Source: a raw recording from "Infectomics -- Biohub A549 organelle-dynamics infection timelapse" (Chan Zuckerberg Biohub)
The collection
Live A549 human lung adenocarcinoma cells carrying fluorescent reporters are imaged in 3D over time on the Mantis label-free and light-sheet microscope, with and without virus, to follow organelles during infection. With this marker there are 4 uninfected fields (well A2) and 16 Zika virus fields at MOI 5 (well B2). Fields of one well can overlap.

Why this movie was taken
It is an uninfected control, with no virus or vehicle added. Left: fluorescence projection; green = SEC61B (endoplasmic reticulum), magenta = pAL17 (viral infection reporter). The archive labels the plate G3BP1; SEC61B is inferred from the plate name and signal pattern. From general knowledge, not the record, such sensors are ER-anchored and move into the nucleus when a viral protease cuts them. Right: label-free phase, one plane. 67 frames, 30 min apart, 3 to 36 h after the other wells were infected; 0.227 µm per pixel. Frame 5 is empty (black). The projection may not span the whole cell depth; contrast is fixed, gamma 0.7, and bright parts can saturate. Bleaching, drift and focus are uncorrected. Nobody chose this recording for an event.

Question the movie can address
Without virus, how do the cells, the ER marker and the reporter's location and brightness behave over 33 h, if they change at all?

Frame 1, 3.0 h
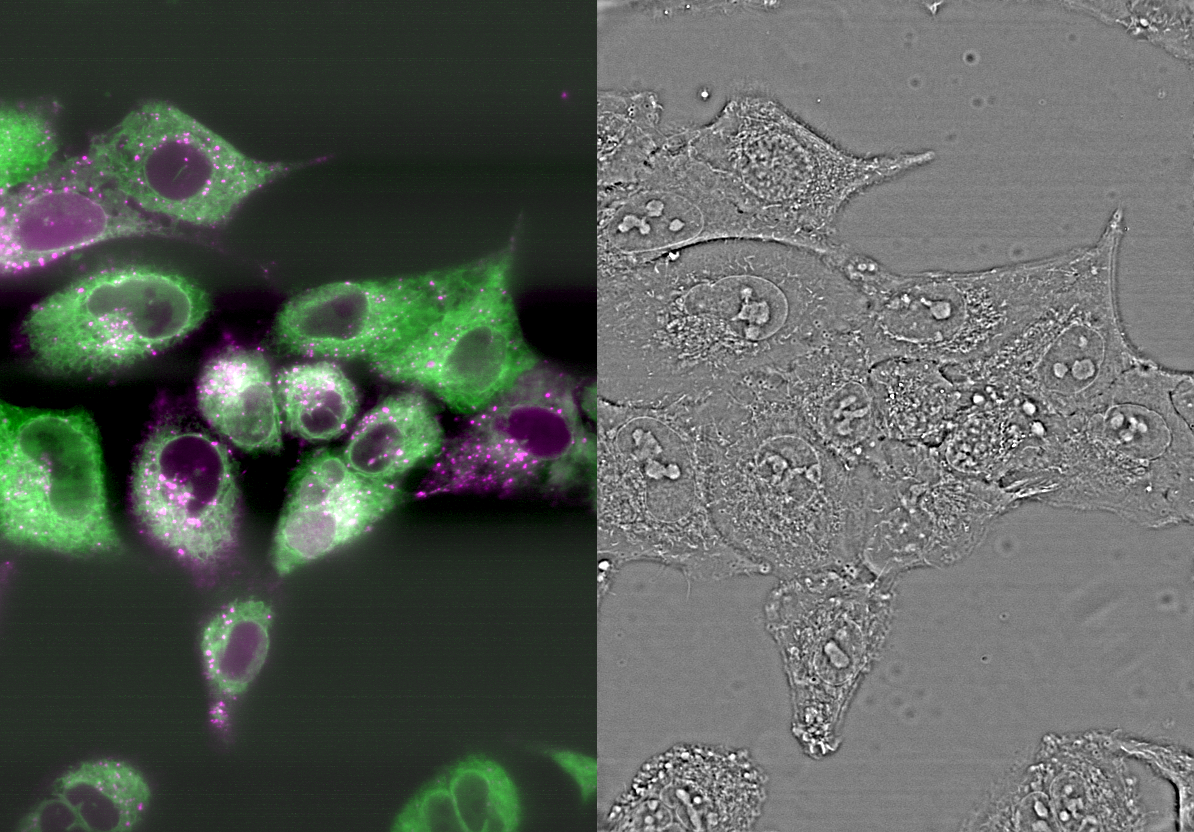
These are A549 lung carcinoma cells, each carrying two reporters. SEC61B, part of the translocon that threads new proteins into the ER, marks the ER and the nuclear envelope continuous with it. The pAL17 reporter is probably an ER-anchored sensor whose fluorescent part enters the nucleus once a viral protease cuts it. A similar flavivirus sensor stayed out of the nucleus in uninfected cells (PMC9640912), so this well asks how much reporter location and ER shape vary through growth, movement and division alone.

The cells look healthy and adherent: they form a loose island, extend tapered processes into open substrate, and have intact nuclei with prominent nucleoli in phase. SEC61B forms a dense perinuclear ER that thins into a network toward the periphery, and it outlines nuclei that are often indented or lobed. The lower part of the central cluster holds several nuclear profiles, from either one multinucleate cell, which would suit this cancer line, or overlapping neighbours.

Reporter level differs greatly between neighbours. Much of it sits in puncta, often gathered in the nuclear indentation, where Golgi and lysosomes commonly lie; these may be lysosomal reporter or aggregates. Some nuclei, clearly the one at the upper-left edge of the island, already hold diffuse reporter. Nuclear signal therefore cannot by itself mean infection; leaky cleavage, free fluorescent protein or out-of-focus cytoplasm could explain it.

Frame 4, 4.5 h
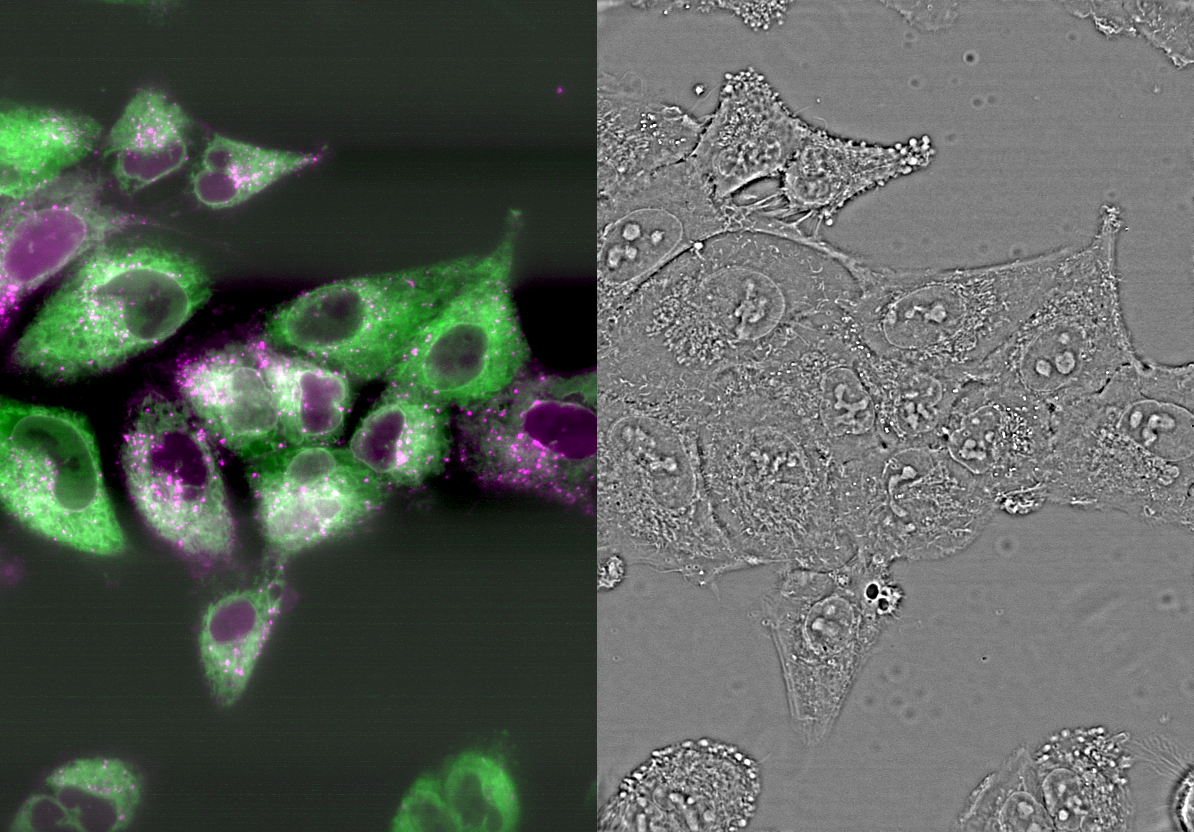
One cell at the upper edge of the island has divided, completing mitosis within about an hour of 3.0 h. Its round nucleus, without distinct nucleoli in phase, suggests it was already preparing to divide then. By 3.5 h it had rounded up, still tethered by retraction fibres, and SEC61B surrounded an irregular central space without a clear nuclear rim, as expected when the envelope opens and ER is pushed away from the chromosomes. Two daughters were present by 4.0 h; now both are respreading with beaded, probably blebbing edges, and SEC61B again outlines their indented nuclei.

The reporter puncta, scattered before division, gather beside each daughter nucleus, probably as microtubules draw Golgi or lysosomes back to the cell centre. The mother's diffuse nuclear reporter fell by about half at 3.5 h, when no envelope enclosed the chromosomes, and was back in both daughter nuclei by 4.0 to 4.5 h. A freely diffusing, importable pool would behave this way without any viral cleavage, although condensed chromosomes may also exclude it for a time.

In the central cluster, two compact, granular cells flatten and their nucleoli become clearer. Elsewhere, ER and reporter patterns largely persist.

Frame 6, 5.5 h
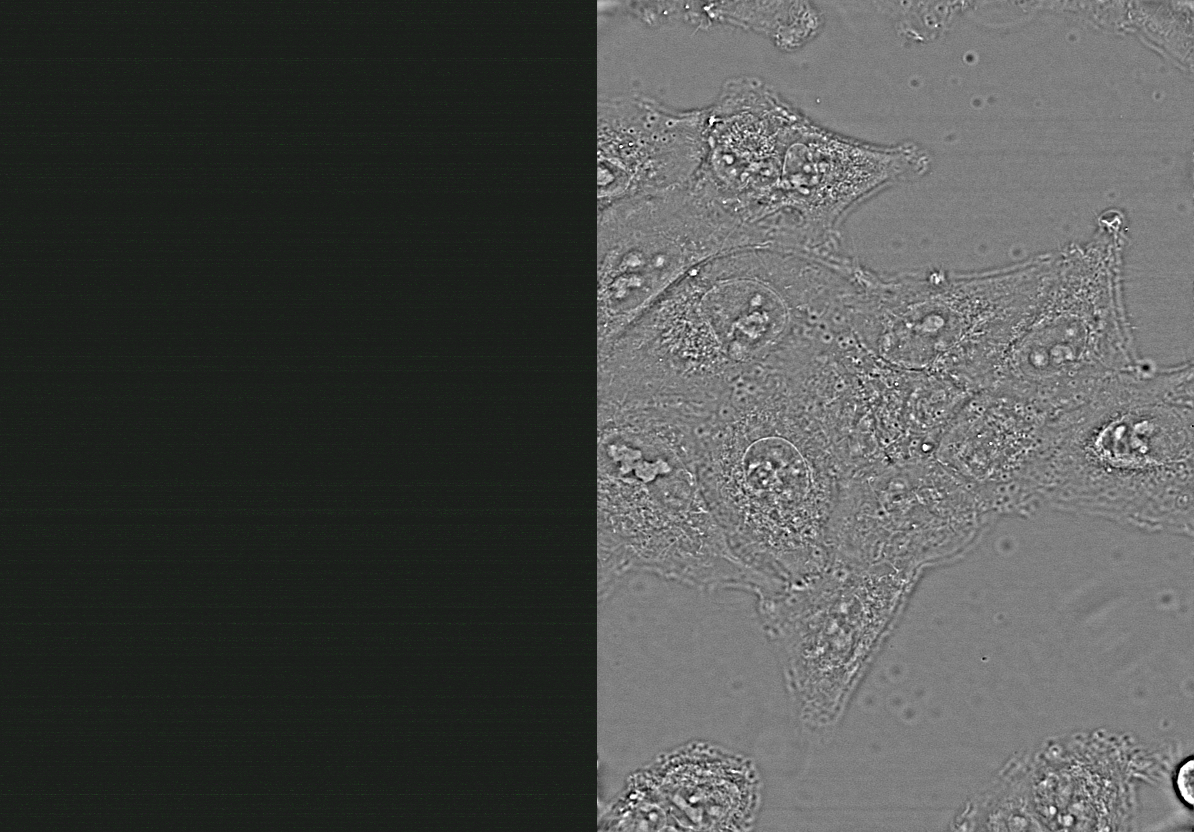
The two daughters are completing their return to interphase shape: within about an hour they have lost most of their beaded, blebbing margins and spread thin, smooth-edged cytoplasm over the gap between them and the island. This fits the cortex relaxing after division, with actin-driven lamellae and new adhesions taking over from retraction fibres, though neither actin nor adhesions are labelled. The tapered cell below the island also spreads, and its base now meets its neighbours broadly, so the sheet is closing up without obvious cell loss.

SEC61B and the reporter cannot be read here, because the fluorescence frame is empty while phase shows the same cells intact; this is missing data, not loss of ER or protein.

Nucleoli in the central cluster are indistinct again, but the whole field is softer, so the focal plane has probably shifted. The flattening seen at 4.5 h still stands: there, the two compact cells changed while the nucleoli of their neighbours stayed equally sharp.

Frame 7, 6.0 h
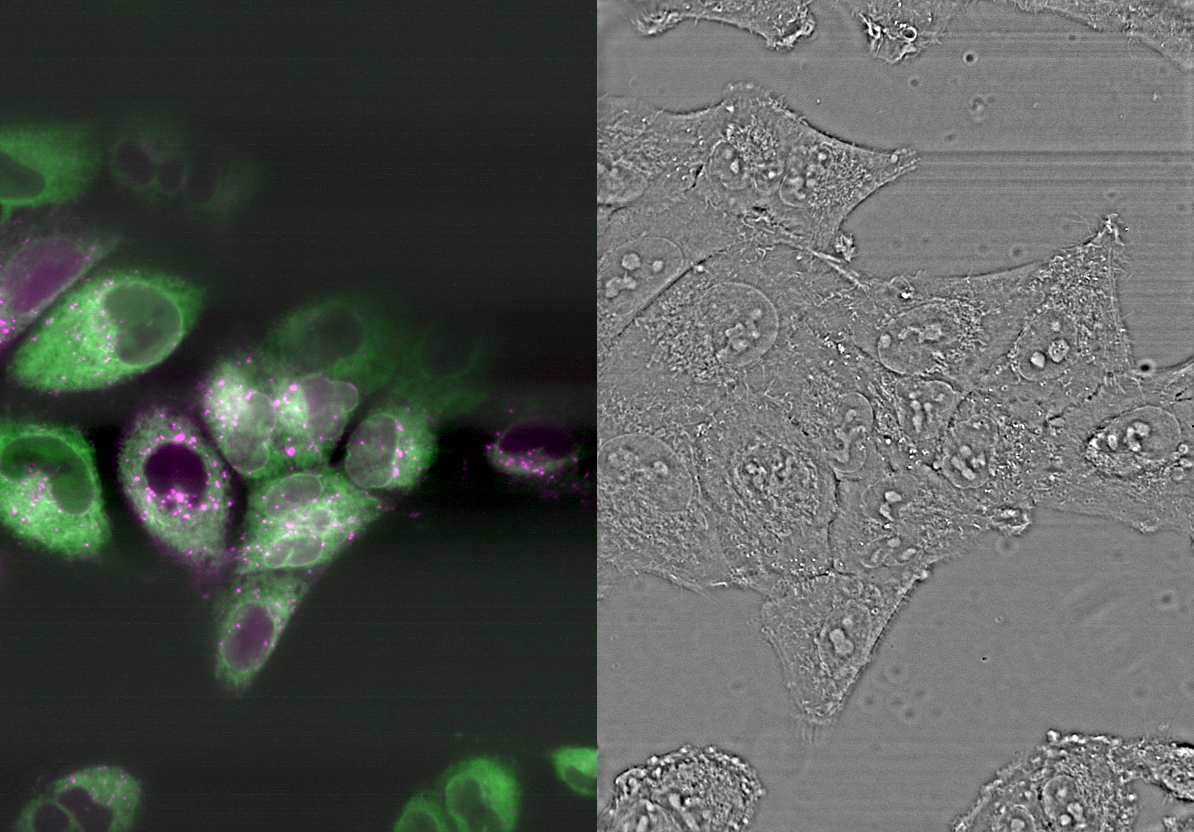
With fluorescence back, the ER and nuclear envelopes look intact after the gap. SEC61B still forms dense perinuclear sheets thinning outward and rims most nuclei, including the several profiles low in the central cluster, so the empty frame hid no collapse.

The reporter also keeps its varied, uninfected pattern. Puncta cluster beside nuclei, diffuse signal lies inside several, including the tapered cell's, while the round nucleus left of the cluster holds only a trace. With no virus present, this favours stable cell-to-cell differences in expression, leakage or reporter turnover over progressive cleavage.

Small dense ruffles appear at the island's upper margin and lower-right edge, probably actin-driven membrane folding as cells probe open substrate. The island otherwise keeps its outline, with no new division or death. Nucleoli are distinct again across the sheet, confirming that the softness at 5.5 h was focal; focus may also accentuate the ruffles.

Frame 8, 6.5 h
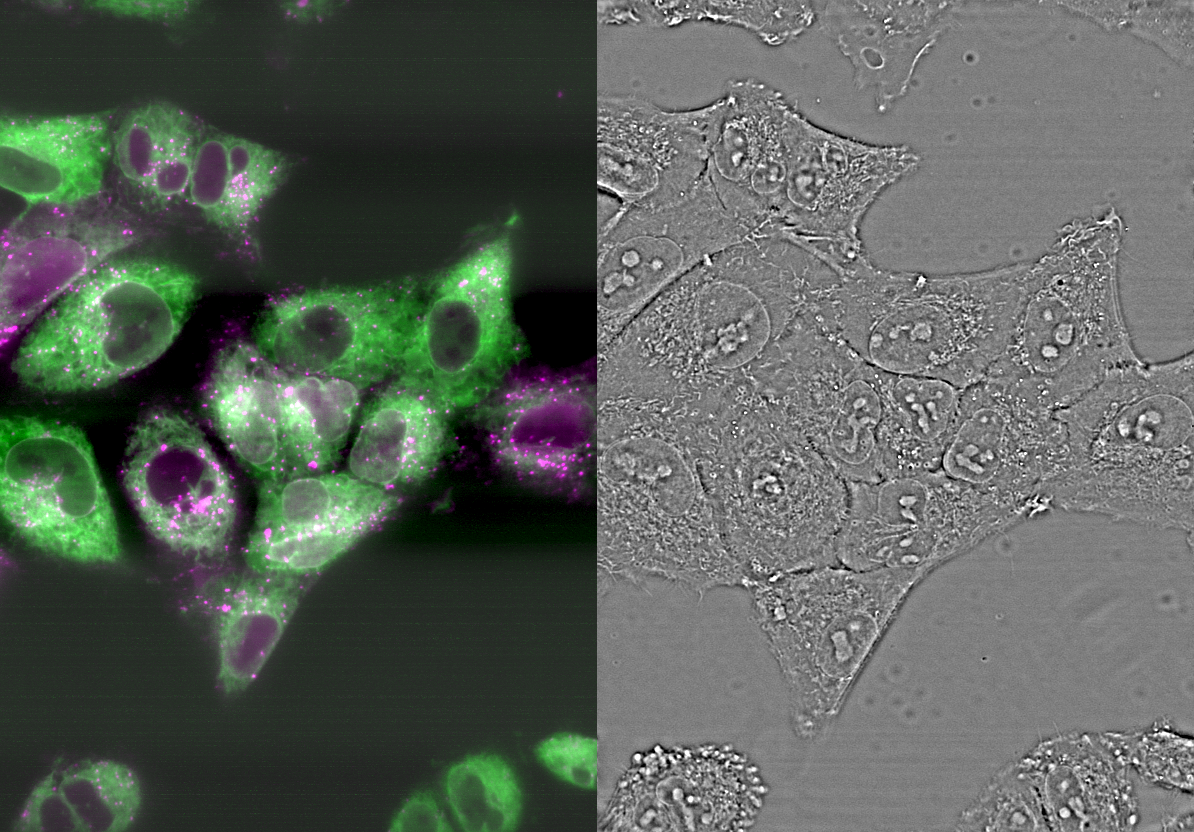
The ER did not surge in 30 minutes. SEC61B and reporter puncta return together in the two daughters and the two cells at the island's upper-right, whose phase outlines barely change, so the imaged depth or illumination probably shifted; dimness at 6.0 h was not lost protein.

The recovered view shows two SEC61B-rimmed nuclear profiles in each daughter, one smaller. These are probably deep lobes or separate small nuclei left by imperfect chromosome segregation; one projection cannot say which. Diffuse reporter remains in both daughters, with puncta beside the nuclei, so the pattern has persisted about two hours after division without virus.

The cell margins remain dynamic. The earlier ruffles shrink, and the lower-right edge draws into a straighter line toward the tapered cell, suggesting actomyosin tension between adhesions. A cell above the island replaces a dense ruffle with a thin pointed protrusion. The cell at lower-left shows more prominent round surface blebs, but its SEC61B nuclear rims persist, so neither mitosis nor death is established.

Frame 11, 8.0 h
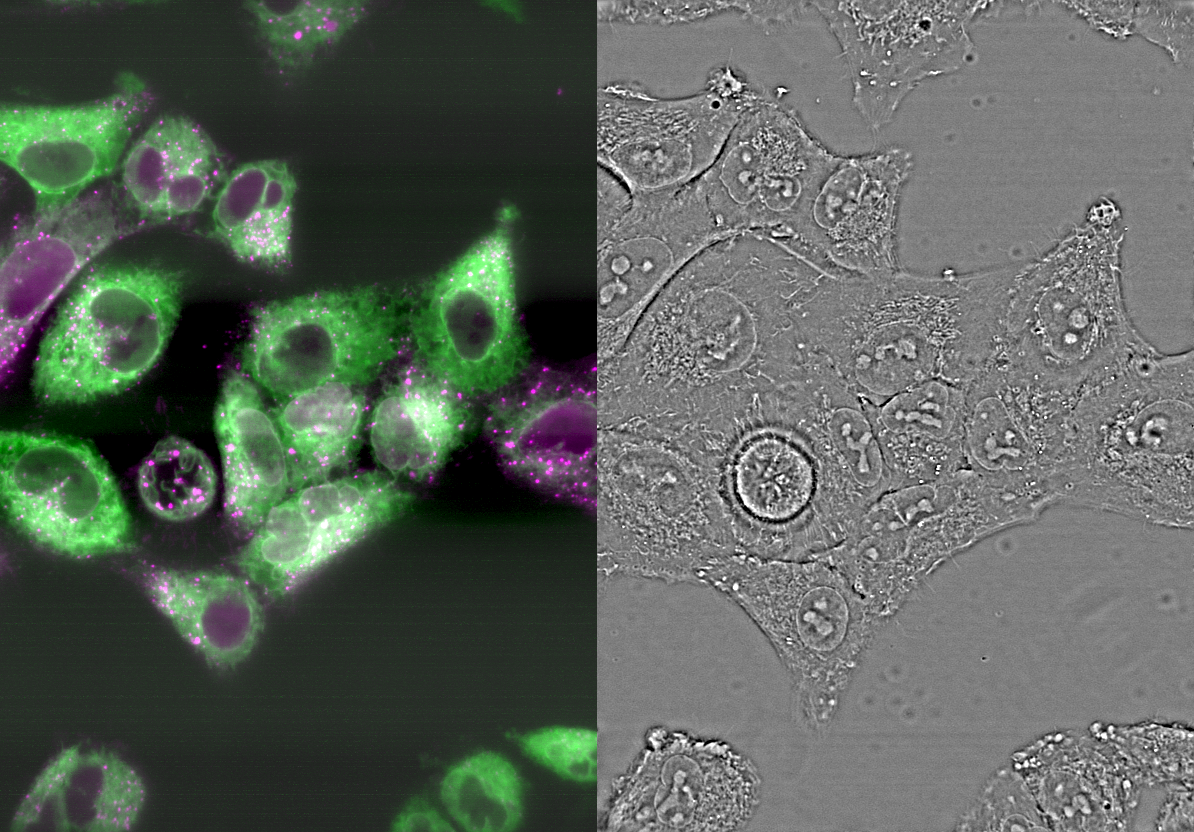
The cell left of the central cluster has entered mitosis. Its nucleus was still enclosed at 7.0 h, with nucleoli already indistinct; by 7.5 h the cell had pulled into an oval on radial retraction fibres, and it is now smaller and nearly spherical, as expected from cortical tension and osmotic swelling pressure. SEC61B no longer draws a nuclear rim: the ER has folded into curved sheets around an irregular central space, probably pushed aside by chromosomes and spindle. A rosette-like centre in phase suggests prometaphase, but DNA is unlabelled.

The reporter puncta, clustered beside the nucleus at 7.0 h, scatter through the rounded cell, as when Golgi and lysosomes lose their central anchoring. The trace of diffuse reporter in this nucleus fades to background at 7.5 h as the envelope opens, so a nuclear pool can disperse without virus.

The earlier daughters move apart, each keeping two nuclear profiles. The lower-left cell's blebs subside, so its blebbing was transient.

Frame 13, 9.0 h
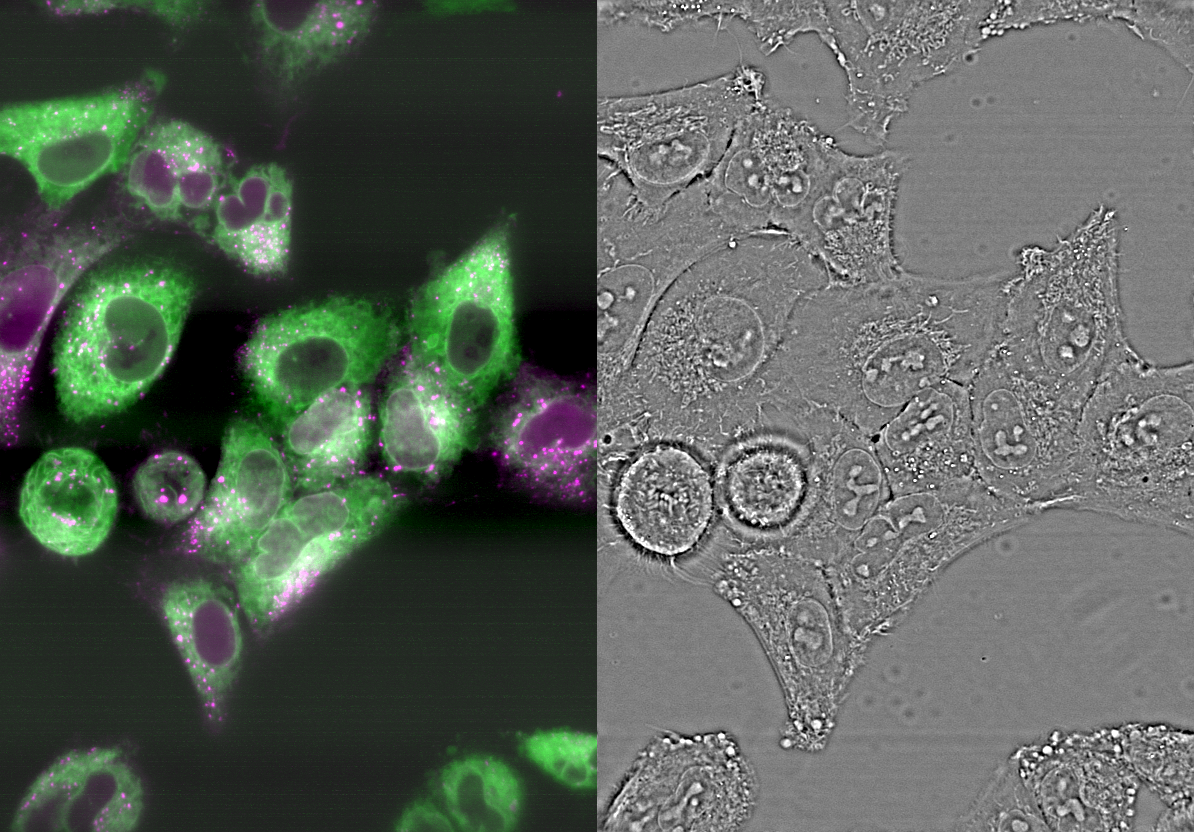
A second cell, the large neighbour to the left of the mitotic one, has now entered mitosis. At 8.5 h it was drawing in its scalloped margin while SEC61B still outlined its indented nucleus. By 9.0 h it is round on short retraction fibres, and the nuclear rim has given way to concentric ER sheets around a central space. Its reporter puncta, previously gathered in the nuclear cleft, now border that space on opposite sides, perhaps around the spindle poles.

The first mitotic cell has stayed round since 7.5 h without visible division, longer than the whole earlier division. Its curved ER sheets have become a hazier, more even signal, and much of its punctate reporter sits in two bright spots. The spindle checkpoint may be delaying anaphase over poorly attached chromosomes, but dying in mitosis cannot be excluded, although it shows no obvious blebbing.

Both cells withdraw from the sheet as they round, exposing substrate beneath the newer one. The tapered cell below lengthens away, its tip first ruffling, then becoming beaded.

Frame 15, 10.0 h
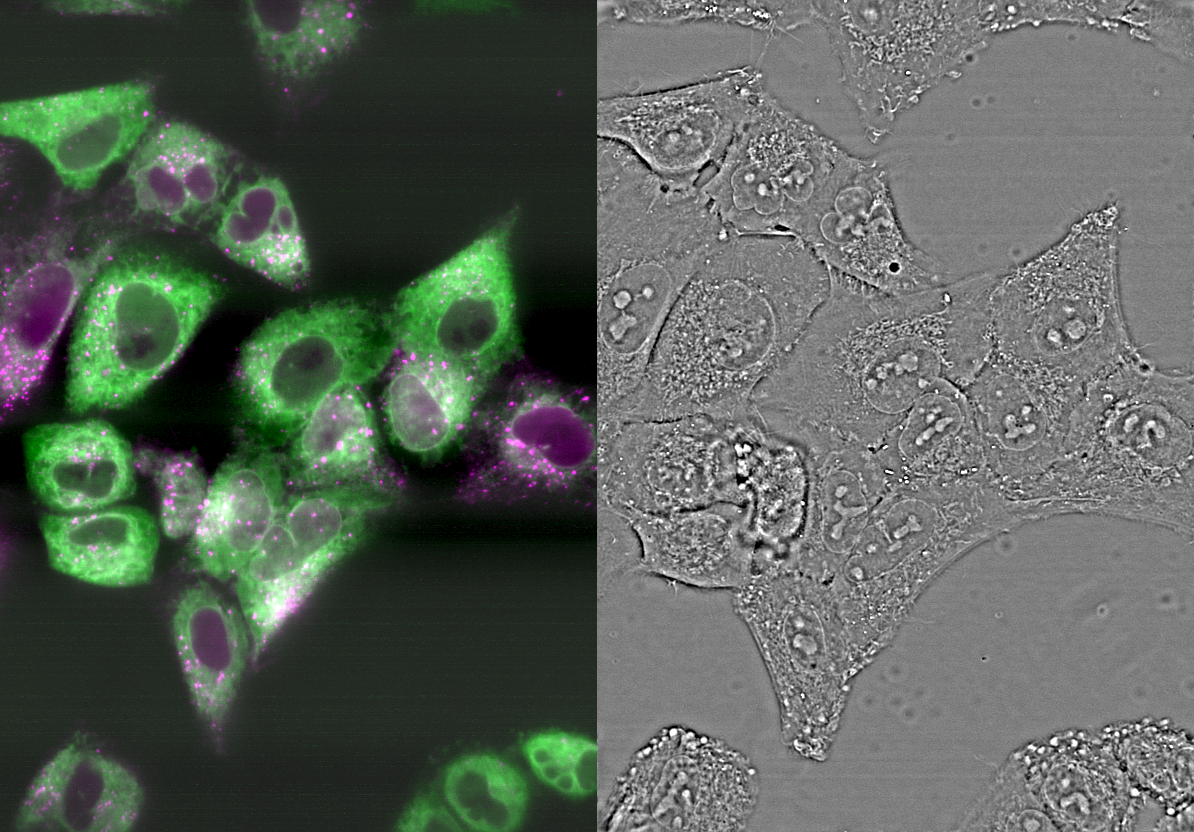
The second cell to enter mitosis has divided, going from a round cell to two flattening daughters within an hour. At 9.5 h its halves were pinched apart by a furrow and blebbing at their far ends, probably where contractile pressure bursts through weaker polar cortex. The daughters separated along the axis of the earlier reporter clusters, supporting their position near the spindle poles. By 10.0 h the blebs are gone and SEC61B rims both nuclei again, one deeply indented, so the nuclear envelope has re-formed. Neither nucleus holds obvious reporter, so passing through open mitosis does not by itself load nuclei with it.

The first mitotic cell stayed round until at least 9.5 h, about two hours, then collapsed into a lobed, blebbing crescent. It shows hazy SEC61B, many reporter puncta, and no clear nuclear rim or daughter pair. Mitotic slippage, failed cytokinesis or early death could each explain this; whether it respreads should help distinguish them.

